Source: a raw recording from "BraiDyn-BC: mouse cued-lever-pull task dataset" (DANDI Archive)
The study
A data collection, not a single experiment. Wide-field calcium imaging of mouse dorsal cortex was combined with behavioural measurements over 15 sessions of learning a tone-cued lever pull for water. The same mice were also imaged at rest and, under anaesthesia, during sensory stimulation.

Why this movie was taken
It is one awake resting-state recording, after training day 15, in a satiated head-fixed male (VG1-GC#78, VGluT1-Cre::Ai162, 218 days old). No tones or rewards; the lever is free to pull. GCaMP6s in excitatory neurons reports population activity through the intact skull, not single cells. Olfactory bulbs are at top, visual cortex at bottom, left hemisphere on the left. Left panel: blue-excited fluorescence, fixed contrast. Right panel: blue minus violet dF/F against each pixel's 25th percentile in the clip, -6.9% (black) to +33.7% (white); some vessel signal may remain. The excerpt covers 0-59.4 s, about 0.3 s per frame (9 raw frames averaged), so faster events are blurred. No spatial scale. Lever pulls: 10.0, 13.9-14.3, 17.7, 22.4-22.7, 24.5-25.1, 41.6-42.0, 42.4, 43.2-45.1, 45.4-48.0, 51.4, 52.8, 55.4, 56.2 s; lick contact: 42.9 s. Load-sensor movement (session average 1) is highest in 42-46 s (3.5, 4.4), also raised in 14-16 s (2.6) and 56-58 s (2.1). The clip was not chosen for its content and may be uneventful.

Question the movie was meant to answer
How does activity across the dorsal cortex vary in an awake mouse without task cues, and does it relate in time or place to spontaneous movement and lever pulls?

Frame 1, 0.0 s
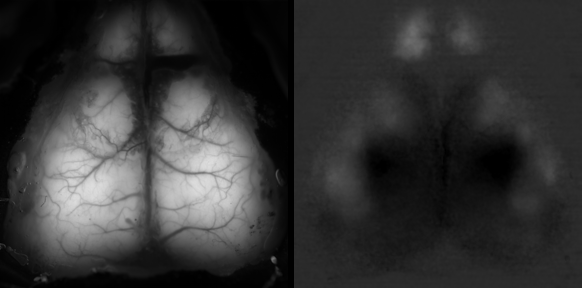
This is the dorsal cortex of an awake, head-fixed mouse, with sensorimotor, parietal, retrosplenial and visual areas lying behind the olfactory bulbs. Its VGluT1-expressing excitatory neurons make GCaMP6s, which brightens when spiking lets calcium into the cell. Each pixel pools many cell bodies, dendrites and axons, and GCaMP6s decays slowly, so the signal follows population activity rather than spikes. Cortical areas are linked through callosal, corticocortical and thalamic loops, and in other awake mice, movement and arousal engage much of this network at once. With no cues or rewards and a satiated animal, the recording asks how much of the variation is spontaneous and how much follows movement or lever pulls.

At the start, no pull is recorded and the cortex is mostly quiet, near or slightly below its own low reference level. The olfactory bulbs are the most active region, perhaps driven by breathing or sniffing. Frontal and lateral cortex are slightly raised on both sides, while paired patches of central cortex, probably limb somatosensory, sit lowest. This near-mirror pattern suggests that the hemispheres share their drive. The low patches mean less activity than usual for those pixels, not necessarily active inhibition, and residual blood signal may contribute along the midline vessel.

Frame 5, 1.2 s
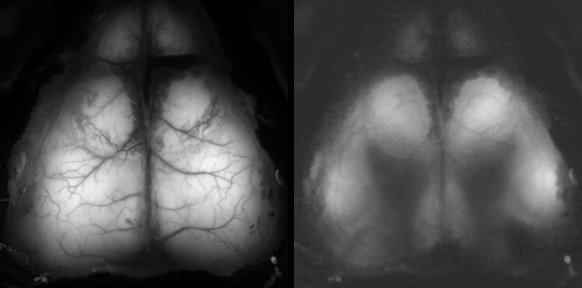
The cortex leaves its quiet state and enters a bilateral activation with no recorded lever pull; the first comes almost nine seconds later. Excitatory neurons in left posterior cortex, probably visual, rise first and weakly by 0.6 s. Then, between 0.6 and 0.9 s, frontal motor, lateral and retrosplenial cortex rise together on both sides and strengthen by 1.2 s. The lateral patches are probably whisker or face somatosensory cortex, slightly stronger on the right.

Such near-simultaneous recruitment suggests shared callosal and thalamocortical drive rather than a wave spreading from the visual patch, although each frame averages 0.3 s and could hide short delays. The central, probably limb, areas recover only modestly, so the drive is selective. Whisking, facial movement or a rise in arousal could produce this pattern, as in other awake mice, but so could internal activity; these frames cannot tell them apart. The olfactory bulbs fade as cortex rises, so their activity follows a different source.

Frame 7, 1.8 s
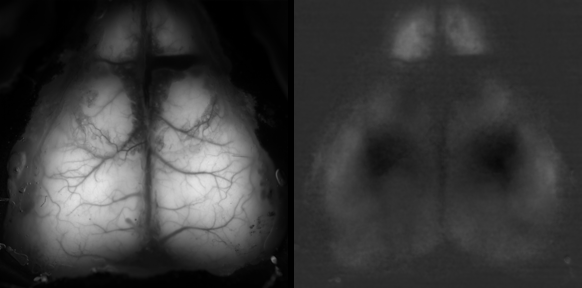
The cortical activation ends as abruptly as it began, so this was a brief shared burst rather than the start of a sustained active state. Frontal motor cortex loses more than half its signal by 1.5 s and is almost back to reference by 1.8 s. GCaMP6s itself takes hundreds of milliseconds to fade, so excitatory firing probably dropped sharply soon after 1.2 s. Lateral, probably whisker or face, cortex falls more slowly, especially on the right, perhaps because sensory input outlasted the frontal drive.

The probable limb areas sink well below reference on both sides, returning to their initial low state. Shared withdrawal of thalamic or callosal drive, or local inhibition, could explain this; residual blood signal may deepen it. The olfactory bulbs brighten again as cortex quiets, repeating the earlier opposition, though two alternations cannot show that the two are coupled. No lever pull accompanies the burst or its end.

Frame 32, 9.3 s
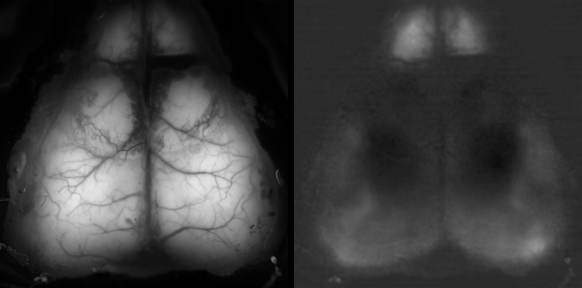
The cortex moves through distinct bilateral states with no lever pull, so its spontaneous activity is not one global rise and fall. After the early burst, the olfactory bulbs surge to about 25% at 2.7 s, and limb, parietal and visual cortex rise with them to 8-10% while medial frontal cortex stays at or just below reference. Load-sensor movement is slightly raised at 2-4 s (0.9, against 0.2-0.3 on either side), so a small body movement with sniffing could drive this pairing. By 4.2 s frontal, lateral and visual areas are all low, yet the limb patches are not, so those patches are not fixed low spots. Frontal and anterolateral sensorimotor cortex then recruits by 5.4 s and is strong at 6.9 s, while visual cortex is first suppressed, mainly on the right, then near reference. By 9.3 s the pattern has reversed: frontal activity is gone, limb areas are low again, and visual cortex and bulbs are raised.

Shifting thalamic and callosal drive probably sets these states; facial movement or arousal could contribute. The bulbs oppose frontal cortex more than cortex as a whole, and here side with posterior cortex. Changes in sniffing could explain this, but breathing is not shown.

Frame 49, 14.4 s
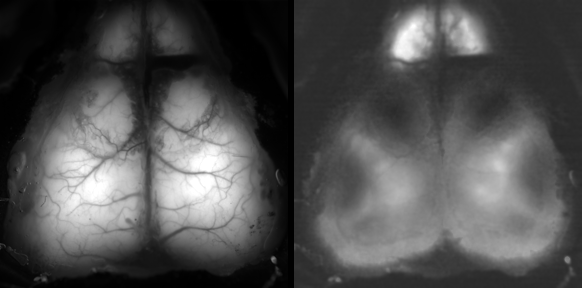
The cortex passes through two lever pulls in different states, so a pull has no single dorsal signature here. Around the brief pull at 10.0 s, frontal and lateral, probably face or whisker, cortex rises on both sides to about 15-20% while the limb areas stay low. This resembles the pull-free burst at 1.2 s, so shared arousal or facial movement may explain it. By 11.1 s nearly all cortex is below reference; right forelimb and retrosplenial cortex then lead a recovery by 12.0 s. At 12.3 s another frontal burst follows without a pull, its lateral part much stronger on the left (about 15% against 5%), perhaps from one-sided whisking.

During the longer pull at 13.9-14.3 s the probable limb areas rise steeply, and by 14.4 s they are the strongest cortical signal, with medial and posterior cortex raised but frontal and lateral patches low. Load-sensor movement rises from 14 s, so limb and trunk feedback probably drives this; its bilateral form suits posture or stepping better than one paw. This supports the limb assignment, though timing alone cannot prove cause.

The bulbs are raised alongside frontal cortex at 10.2 s, so their opposition is not consistent.

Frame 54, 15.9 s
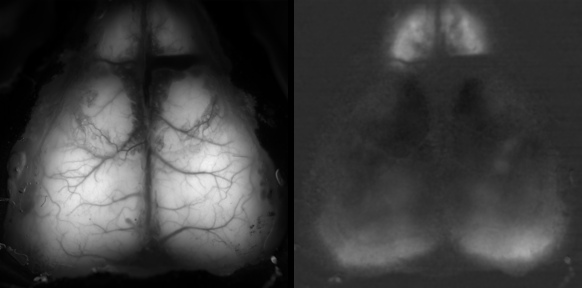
The cortex switches from a limb-centred state to a brief, near-global burst, then falls quiet. Until 15.0 s the probable limb areas stay active on both sides, consistent with continuing limb and trunk feedback, while frontal motor cortex sinks below reference. By 15.3 s frontal cortex is the strongest cortical region, the lateral face or whisker areas have also recruited, and the limb areas have lost some signal, so the burst does not simply add to the limb state.

The speed and symmetry suggest shared thalamic or arousal-related drive, perhaps with frontal rebound from suppression. No pull occurs, but load-sensor movement is raised across 14-16 s, so a body or facial movement could contribute.

By 15.6 s the burst has roughly halved, and by 15.9 s frontal cortex is back at reference, with its medial part below it. Posterior, probably visual, cortex and the bulbs stay raised. The bulbs dip only slightly during the burst, further weakening a strict opposition.

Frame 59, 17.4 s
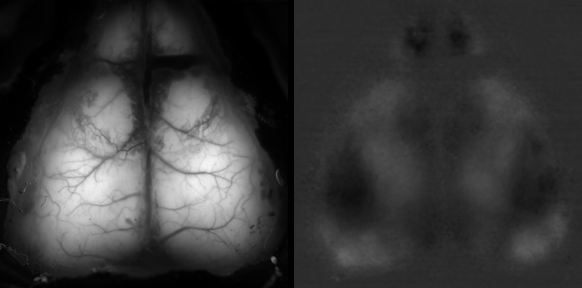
The cortex goes from post-burst quiet back to a weak limb-centred state just before the next pull, at 17.7 s. By 16.2 s frontal motor and lateral cortex, both recruited in the 15.3 s burst, fall below reference on both sides. Frontal cortex then recovers gradually while the probable whisker or face areas stay low, so the two share a drive only part of the time. Reduced whisking or local inhibition could hold the lateral areas down; residual blood signal after the burst may contribute.

The probable limb areas, perhaps with adjacent parietal cortex, rise by 16.8 s and then fade slightly as anterolateral frontal cortex recruits by 17.4 s. Because this precedes the recorded pull, it cannot be feedback from it; paw repositioning, posture or preparation are possible, but one sequence cannot separate them.

Visual cortex wanes, lasting longest on the right. The bulbs stay active until 16.8 s, then fall below reference by 17.4 s, perhaps because sniffing changed.

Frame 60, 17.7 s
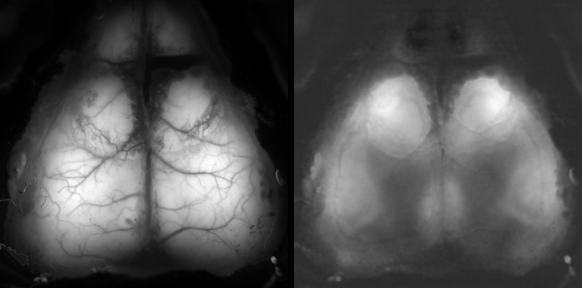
The excitatory network erupts from the weak limb-centred state into the large frontal burst within one frame, coinciding with the brief lever pull at 17.7 s. Frontal motor cortex brightens steeply on both sides, most strongly in the anterolateral part that was already slightly raised at 17.4 s and now reaches about 30%. The lateral, probably whisker or face, areas flip from below reference to clearly active, and retrosplenial cortex joins them. Such a fast bilateral rise suggests synchronous firing under shared thalamic, callosal or arousal-related drive.

The probable limb areas gain far less, about 4% at the hindlimb and up to 9% nearer the forelimb, against some 25% in anterolateral frontal cortex. With parietal and visual cortex they are now among the least active regions, so neither a limb command nor paw feedback alone explains the burst. Its layout repeats the pull-free burst at 1.2 s and the frontal and lateral part of that at 15.3 s, so the pull may be one part of a wider facial or arousal event. At 0.3 s per frame, whether the burst led or followed the pull is unresolved. The bulbs stay low, so they do not share this drive.

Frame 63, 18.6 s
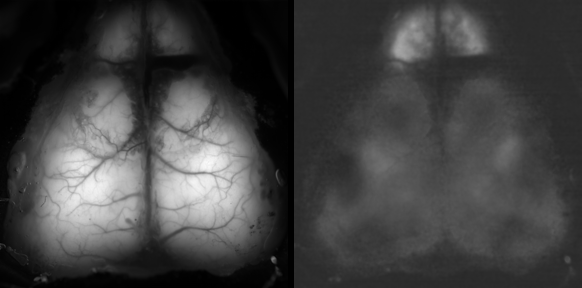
The excitatory network drops out of the frontal burst within about 0.6 s, and a much smaller, more local activation follows. Frontal motor, lateral and retrosplenial cortex lose about half their signal by 18.0 s, and frontal and lateral cortex have lost three-quarters by 18.3 s. Given GCaMP6s's slow decay, firing probably collapsed soon after the pull, as in the burst at 1.2 s. By 18.6 s the core of frontal cortex and the lateral, probably whisker or face, cortex are near reference, lowest on the left.

A compact patch in each hemisphere stands out by 18.3 s as its surroundings fade and strengthens slightly by 18.6 s, just anterolateral to the formerly low central areas. This is probably forelimb somatosensory cortex. Paw feedback after the pull could drive it, but the delay and the bilateral form also suit later paw repositioning or posture.

The olfactory bulbs climb steadily from near reference to become the strongest signal. Renewed sniffing is likely, and this again follows a frontal burst, though the earlier exceptions still argue against strict coupling.

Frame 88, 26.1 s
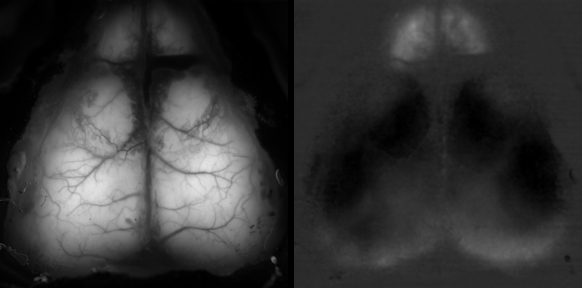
The excitatory network moves through several bilateral states, and the pull at 24.5-25.1 s meets a frontal burst that gives way to a limb-centred state. At 19.8 s, with no pull, frontal and lateral face or whisker areas are active while visual cortex falls below reference. By 21.0 s the probable forelimb and hindlimb areas weakly dominate and posterior cortex remains low, more so on the left. At 21.6-21.9 s a full frontal burst, with lateral and retrosplenial cortex, fires about half a second before the pull at 22.4 s and is already fading by 22.2 s; preparation is possible, but similar bursts need no pull.

At 24.6 s frontal and lateral cortex jump to about 20% while the hindlimb areas reach only 6%. By 24.9 s recruitment is nearly cortex-wide, and by 25.2 s frontal signal is almost gone and limb, parietal and visual cortex lead. Movement feedback following a shared burst fits this order, and load-sensor movement is modestly raised. Right forelimb cortex is brightest at 24.9 s, although this mouse was trained to pull with its right paw, represented mainly on the left, so the asymmetry does not simply map the pulling paw.

By 26.1 s medial frontal and lateral cortex are deeply below reference while right visual cortex stays raised. Drive was probably withdrawn selectively, but blood-flow residue may deepen the trough. The bulbs stay bright through the pull and into the trough.

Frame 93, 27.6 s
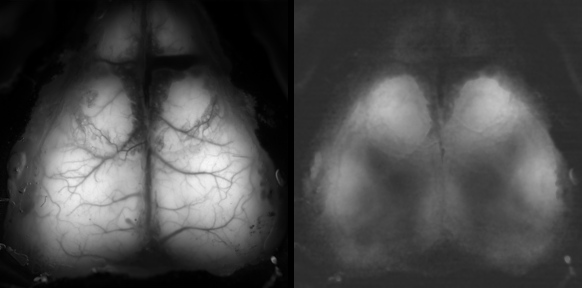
The excitatory network climbs out of its post-pull trough in stages, then fires another frontal burst without a recorded pull. Frontal and lateral, probably whisker or face, cortex sink further at 26.4 s. Anterolateral frontal cortex, perhaps orofacial or premotor, recovers first and is active on both sides by 26.7 s. Medial frontal cortex follows, while the lateral areas stay deeply low until 27.0 s, so the trough does not lift as one; regional drive probably returns at different times, although blood residue could also differ between areas.

By 27.3 s most cortex is near reference. One frame later frontal motor, lateral and, more weakly, retrosplenial cortex rise together, leaving the probable limb areas lowest. This repeats the earlier bursts and strengthens the case for a shared network state that needs no pull. Release from suppression may favour it, but unrecorded facial movement or arousal remains possible. The bulbs fade before the burst and stay near reference during it, as at 17.7 s.

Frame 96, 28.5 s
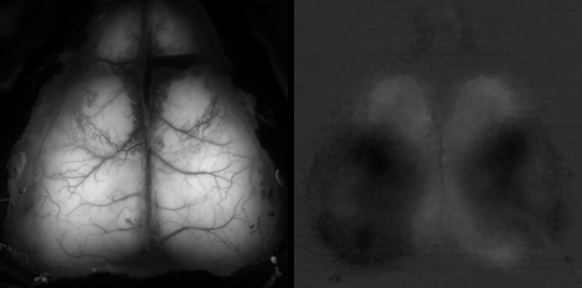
The frontal burst collapses in stages, leaving a weakly active band of medial cortex and deeply quiet limb areas. Frontal excitatory neurons begin to fade by 27.9 s, while lateral, probably whisker or face, cortex and retrosplenial cortex hold up. By 28.2 s frontal and lateral cortex have both lost about two-thirds of their signal; the lateral patches persist in shrunken form, then vanish by 28.5 s, while frontal cortex stays slightly raised. Lateral cortex thus starts to fall later but finishes sooner, so sensory input may briefly outlast the frontal drive without sustaining lateral cortex.

By 28.5 s the probable forelimb and neighbouring limb areas are deeply below reference on both sides, though they were among the least recruited in the burst. Blood residue following local activity therefore explains this trough poorly; withdrawn thalamic drive or inhibition fits better, though neither is shown. The raised frontal cortex sets this apart from the 26.1 s trough.

Posterior, probably visual, cortex diverges: the right medial part is raised while the left is low, so hemispheric coupling is not complete. No pull is recorded.

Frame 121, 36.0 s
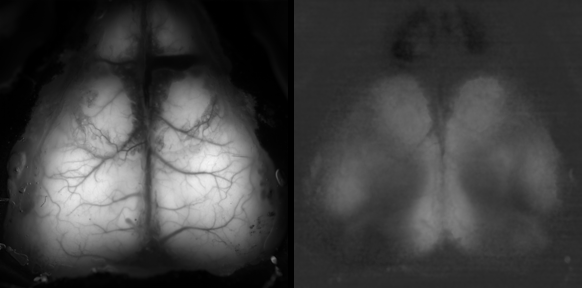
The excitatory network passes through several distinct bilateral states without a recorded pull, ending in a midline state led by retrosplenial cortex. At 29.7 s frontal cortex is strongest; by 30.9 s compact lateral patches, probably whisker cortex, match or exceed it. Whisking could sustain them, but it is not shown.

By 32.4 s the lateral patches have given way to posterior, probably visual, cortex, which at 29.7 s was raised only on the right and is now active on both sides, still right-dominant. At 33.6 s it remains active alongside the probable limb areas while medial frontal cortex is low. Eye or postural movement, or internal activity, could drive this pairing.

Most cortex is quiet at 34.8 s, with limb and lateral areas below reference. By 36.0 s retrosplenial, medial frontal and lateral cortex are active. Retrosplenial and medial frontal areas are strongly interconnected in mice, so recurrent corticocortical drive is plausible; the signal flanks the midline vessel, making blood residue alone unlikely. The bulbs are low both in the 34.8 s quiet and now, again arguing against strict opposition.

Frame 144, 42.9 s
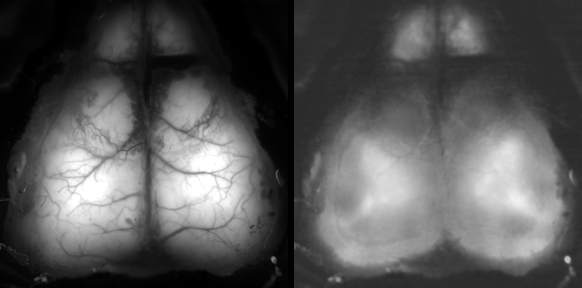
The excitatory network passes from weak, shifting states into the strongest limb-centred activation so far, as the mouse enters its most vigorous movement. At 37.2 s retrosplenial cortex has dropped out while frontal and lateral, probably face or whisker, cortex are active. By 39.6 s most cortex is near reference, except a left patch, probably forelimb, raised without a recorded pull.

Anterolateral frontal cortex flares on both sides three times, at 38.7 s (about 15%), 40.5 s and 41.4 s (10-12%), with medial frontal cortex at only 1-6%. The first two come without a pull and the last around the onset of the pull at 41.6 s, so orofacial movement or recurring premotor bursts explain them at least as well as preparation. At 41.7 s, early in that pull, the limb areas are only modestly raised.

By 42.9 s, after a second pull and as load-sensor movement climbs, the limb areas and adjacent parietal cortex are intensely active on both sides and visual cortex is raised, while frontal cortex lags. Body-movement feedback plus arousal fits better than a single pull or the coincident lick; some blood residue may remain. The bulbs rise with the limb areas from the start of the pull, perhaps with sniffing.

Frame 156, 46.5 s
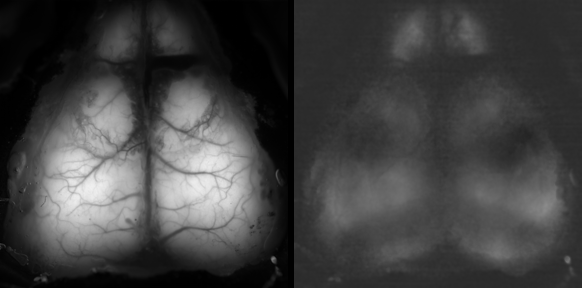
The excitatory network holds its limb-centred state for almost three seconds of vigorous movement, then fires a frontal burst and lets the limb state go while the lever is still pulled. The limb and parietal areas stay near 22-33% on both sides through 45.6 s, with a right posterolateral focus at 43.5-44.1 s, probably the medial edge of whisker cortex or adjoining trunk. Visual cortex stays raised, as V1 does in running mice (PMC8967903), and the bulbs peak at 44.4-45.0 s, perhaps with sniffing.

Meanwhile anterolateral frontal cortex sinks to a bilateral trough of about -5% by 44.7 s. The right face or whisker area falls below reference by 45.3 s, while its left partner only returns to near reference. Frontal cortex had not been strongly active, so withdrawn drive or inhibition fits better there; the right lateral area had reached about 22% at 43.2 s, so local blood residue is possible there.

At 46.2 s frontal and lateral cortex jump to about 16-22% with no new pull, as the limb signal halves, and drop to 4-10% by 46.5 s. As at 15.3 s, the burst closes a limb-centred state in which frontal cortex was depressed, which suits rebound or a change of movement. Limb activity follows the strong load-sensor movement of 42-46 s better than lever position.

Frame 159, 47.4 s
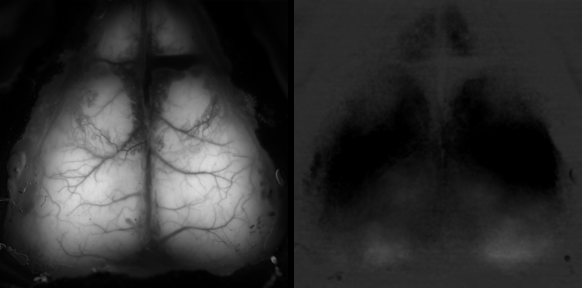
The excitatory network now sinks into its deepest quiet so far, while the mouse still holds the lever. The drop follows the 46.2 s frontal burst and starts by 46.8 s in anterolateral somatosensory cortex, probably the face or forelimb areas; by 47.4 s it spans lateral and medial frontal cortex on both sides, reaching the display floor, so its true depth is hidden. The limb and parietal areas lose their remaining activity but fall less, although they had been the most active for longest, so local blood residue alone explains the trough poorly, though the brief burst could have left some.

Anterolateral frontal cortex flares on both sides at 47.1 s and is gone one frame later, perhaps a brief orofacial movement or preparation for release at 48.0 s. Visual cortex stays slightly raised, more on the right, as in the 26.1 s trough. That trough also followed a frontal burst and widespread activation, so withdrawn arousal or thalamic drive after movement is a likely cause of both, with delayed blood flow possibly deepening them. The bulbs fall below reference, perhaps because sniffing eased.

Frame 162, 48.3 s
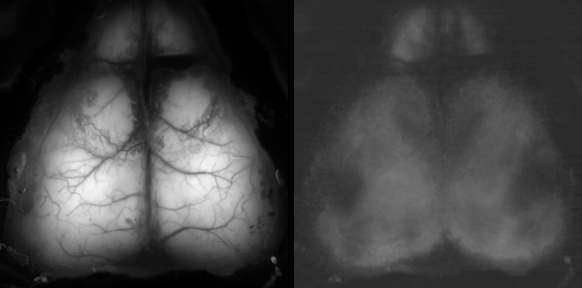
The excitatory network escapes its deep quiet within one frame and rebuilds, from front to back, into a broad, moderate activation around the lever's release at 48.0 s. Anterolateral frontal cortex flares again on both sides at 47.7 s, repeating the flare at 47.1 s, while a compact strip just behind it, probably face or forelimb somatosensory cortex, stays low. The flare has faded by 48.0 s. The repeat suggests recurring orofacial movement or premotor bursts, though no lick contact is recorded; frame averaging could hide a faster rhythm.

Limb and parietal areas then rise modestly and, by 48.3 s, retrosplenial, visual and lateral frontal cortex join them. Medial frontal and the lateral, probably whisker, areas lag, so this is not the usual frontal burst. Returning arousal, with postural feedback after release, is plausible. The bulbs rise too, perhaps with renewed sniffing.

So fast a recovery also argues against delayed blood flow as the main cause of the preceding trough.

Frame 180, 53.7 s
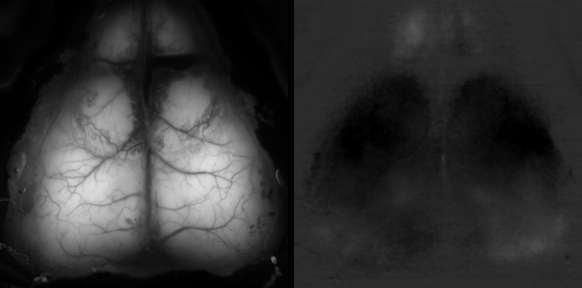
The excitatory network rebuilds from posterior cortex, enters a limb-centred state around one pull, fires the large frontal burst at the next, then collapses. By 49.2 s the broad activation has gone and the lateral somatosensory areas are low on both sides, while a left visual patch stands out and persists at 50.1 s. By 51.0 s, before the 51.4 s pull, visual cortex is strongly active on both sides, with limb and parietal areas raised. Visual input or rising arousal could drive this.

At 51.3-51.6 s, around that pull, the limb and parietal areas peak at 16-19% and load-sensor movement is raised. Right forelimb (22-24%) and right lateral cortex (20-24%, against 8-9% on the left) are strongest. The lateral focus mirrors the site that answered right-whisker stimulation in this mouse, so left whisker input is likelier than trunk. Medial frontal cortex lags and is below reference by 52.5 s. At the 52.8 s pull frontal, lateral and retrosplenial cortex dominate, with limb areas among the lowest, as at 17.7 s. The two pulls thus meet different states, though the burst layout recurs.

By 53.7 s frontal and anterolateral sensorimotor cortex lie far below reference; right visual cortex is only slightly raised. Withdrawn shared drive is likely, but blood residue could contribute after so strong a burst.

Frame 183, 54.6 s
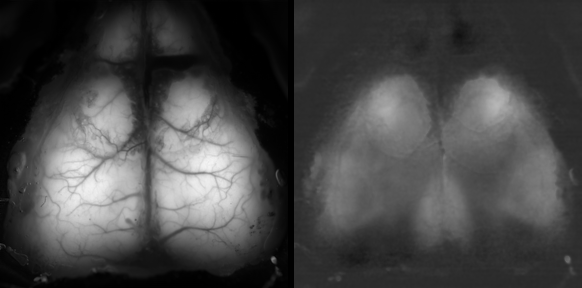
The excitatory network leaves its post-burst trough in two steps, then fires another large frontal burst with no pull until 55.4 s. Anterolateral frontal and adjoining sensorimotor cortex, deeply low at 53.7 s, flare strongly on both sides by 54.0 s. So fast a reversal makes blood residue a minor explanation for that trough. By 54.3 s the flare has largely faded and limb, parietal and retrosplenial cortex are weakly raised, while the lateral, probably whisker, areas stay low.

By 54.6 s frontal, lateral and retrosplenial cortex rise together. The limb areas gain less, and far posterior visual cortex is lowest. The sequence of trough, anterolateral flare and burst resembles that at 26.4-27.6 s, so rebound from low drive may favour the burst, with the anterolateral flare perhaps reflecting orofacial or premotor activity. Preparation for the coming pull is possible but not needed, since similar bursts occur without one. The bulbs fall as the burst begins, perhaps because sniffing changed.

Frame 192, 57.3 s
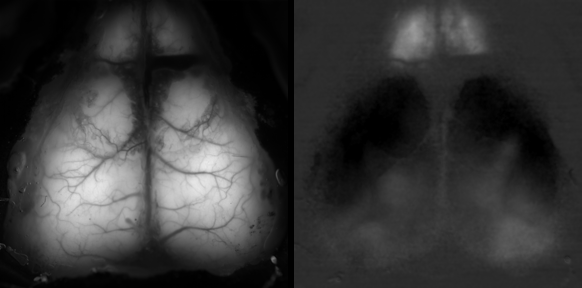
The excitatory network switches from the frontal burst to a limb-centred state around the pull at 55.4 s, adds a near-global burst at the pull at 56.2 s, then sinks into another frontal and lateral trough. By 55.2 s the first burst has flattened into weak, even activity. By 55.5 s the limb and parietal areas are rising on both sides, with a right posterolateral focus, probably whisker cortex, and visual cortex is strong by 55.8 s. Paw and postural feedback is plausible, and the right focus recalls 43.5-44.1 s and 51.6 s.

Anterolateral frontal cortex meanwhile falls below reference by 55.8 s, as during the vigorous movement, then jumps to about 18% at 56.1 s together with lateral and forelimb cortex while the limb areas stay active. As at 15.3 and 46.2 s, a burst thus follows frontal depression within a limb-centred state. So quick a reversal favours withdrawn drive or inhibition over blood residue; frame averaging hides whether the burst led the pull.

Frontal signal is gone by 56.7 s, and by 57.3 s frontal and lateral cortex are deeply low and limb activity has mostly faded, leaving right visual cortex raised, as after earlier activations. The bulbs brighten strongly, peaking near 56.7 s, perhaps with sniffing. The load sensor's coarse 56-58 s rise cannot time these steps.

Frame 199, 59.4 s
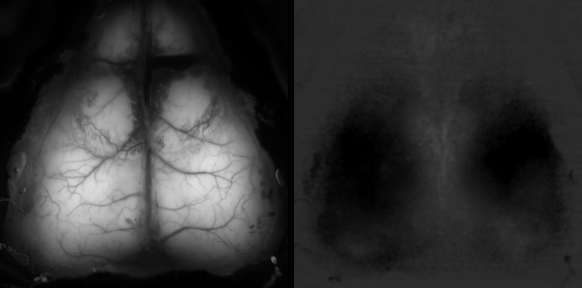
The excitatory network climbs out of its trough, dips again, fires one more frontal burst and falls quiet, with no pull after 56.2 s. Anterolateral frontal cortex flares weakly on both sides at 57.9 s (about 6%); by 58.2 s the flare has gone and the limb and parietal areas are barely above reference, while the lateral face or whisker areas stay low. At 58.5 s frontal and lateral cortex drop to about -5% once more, and by 58.8 s anterolateral frontal cortex reaches about 16%. The order resembles the 53.7-54.6 s sequence, but the weak flare and second dip make it a looser repeat. Rebound from low drive could still produce such bursts without a pull.

The burst is narrower than most: medial frontal cortex reaches only 9%, lateral cortex joins only weakly, and visual cortex sinks deeply, staying low at 59.1 s as frontal activity fades. By 59.4 s visual cortex is closer to reference, while lateral somatosensory and limb areas are low on both sides. So quick a shift suggests redistributed thalamic or inhibitory drive more than blood residue. The bulbs fade to reference, perhaps as sniffing eased.

Across the clip, body movement tracks limb and parietal activity best, and the bulbs also follow it; frontal bursts occur with or without pulls.

